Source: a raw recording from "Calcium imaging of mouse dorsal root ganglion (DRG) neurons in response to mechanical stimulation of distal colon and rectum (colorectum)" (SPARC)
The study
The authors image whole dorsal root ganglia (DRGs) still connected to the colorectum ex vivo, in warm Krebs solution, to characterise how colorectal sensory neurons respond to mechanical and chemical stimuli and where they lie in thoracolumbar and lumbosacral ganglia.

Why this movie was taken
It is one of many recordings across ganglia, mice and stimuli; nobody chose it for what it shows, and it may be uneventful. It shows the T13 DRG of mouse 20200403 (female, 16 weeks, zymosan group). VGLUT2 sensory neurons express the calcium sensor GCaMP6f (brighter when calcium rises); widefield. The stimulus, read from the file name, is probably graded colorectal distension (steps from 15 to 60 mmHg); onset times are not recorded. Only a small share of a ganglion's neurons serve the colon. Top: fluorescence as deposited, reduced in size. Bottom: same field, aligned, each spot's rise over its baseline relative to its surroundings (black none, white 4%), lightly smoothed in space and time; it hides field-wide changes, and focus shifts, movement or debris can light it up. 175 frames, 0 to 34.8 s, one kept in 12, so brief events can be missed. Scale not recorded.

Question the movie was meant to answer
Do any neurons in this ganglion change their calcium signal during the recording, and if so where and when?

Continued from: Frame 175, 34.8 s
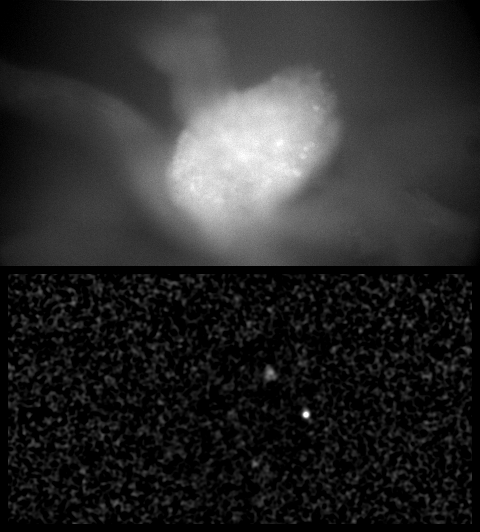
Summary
Sensory neurons of this T13 ganglion convert spikes into calcium entry at the soma, which GCaMP6f reports until the calcium is cleared. Most cells stayed at rest while a few fired in separate bouts. The whole tissue shifted slightly and held its position four times, at about 7–11.5, 13–18, 19.7–24.5 and 26–31 s. Two other distension recordings of this ganglion show the same pattern and two shear recordings do not, so the shifts probably mark four distension steps. One mid-ganglion neuron began active, recovered by about 4.2 s, rose again from 7.8 s, peaked at 9.0 s, and dwindled with small renewed rises to about 15.5 s. A blurred margin patch rose weakly (about 18.5–26 s). A small flank neuron began at 22.2 s, burst about every 1.2 s from 23.6 s, fired strongly near 27–28 s, and fired again from 31.6 s to the end. A compact neuron rose from 25.6 s, peaked near 28.2 s and stayed raised. A weaker neuron in the broad half joined from 30.6 s. Spike trains are inferred from calcium.

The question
Yes: a few neurons change their calcium, and the movie shows where and when clearly for the strongest. The mid-ganglion neuron (0–4, 7.8–15.5 s), the flank neuron (22–31, 31.6–34.8 s) and the compact neuron (25.6–34.8 s) are the firmest; the frames at 0.0, 9.0, 24.8, 27.6 and 34.8 s show them. The broad-half neuron (30.6–34.8 s) is probable. The margin patch, blurred neighbour and nerve-side cell are weaker candidates. The steady patch on the nerve-like side early on is probably not calcium, and the far-margin signals at 18.2 and 31.4 s are movement. No cell follows all four probable steps, so none can be firmly assigned to distension or to the colon.

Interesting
1. The mid-ganglion neuron rose about 1 s after the probable first step, only weakly after the second, and not at all in the later ones, although it was also active before any step. An adapting or desensitising afferent, or a spontaneous bout, would both fit; low to moderate confidence. Test with recorded pressure, repeated equal steps and unstimulated controls.

2. The flank and compact neurons rose together near 26.6 s, early in the probable fourth step, and again near 31.6 s, just after it ended. Firing that starts between steps and outlasts the last one could be after-discharge of sensitised afferents or spontaneous activity; low to moderate confidence. Test with synchronised pressure and motility recording, saline-treated controls, and severing the nerve.

3. The long recoveries are mostly not slow clearance. Each is interrupted by renewed rises, whereas uninterrupted falls take about 1 to 2 s, as reported for GCaMP6f in other DRG somata (PMC6513768). The renewed rises are fairly secure; the spike rates behind them are not. Test by imaging at full frame rate with intracellular recording.

4. The compact neuron lies little more than a soma width from the first neuron, with the blurred cell beside it. Shared targets or gap-junction coupling, which colitis increases in mouse DRGs (PMC4602093), could explain this, as could chance; low confidence. Test with colonic retrograde tracing and a gap-junction blocker.

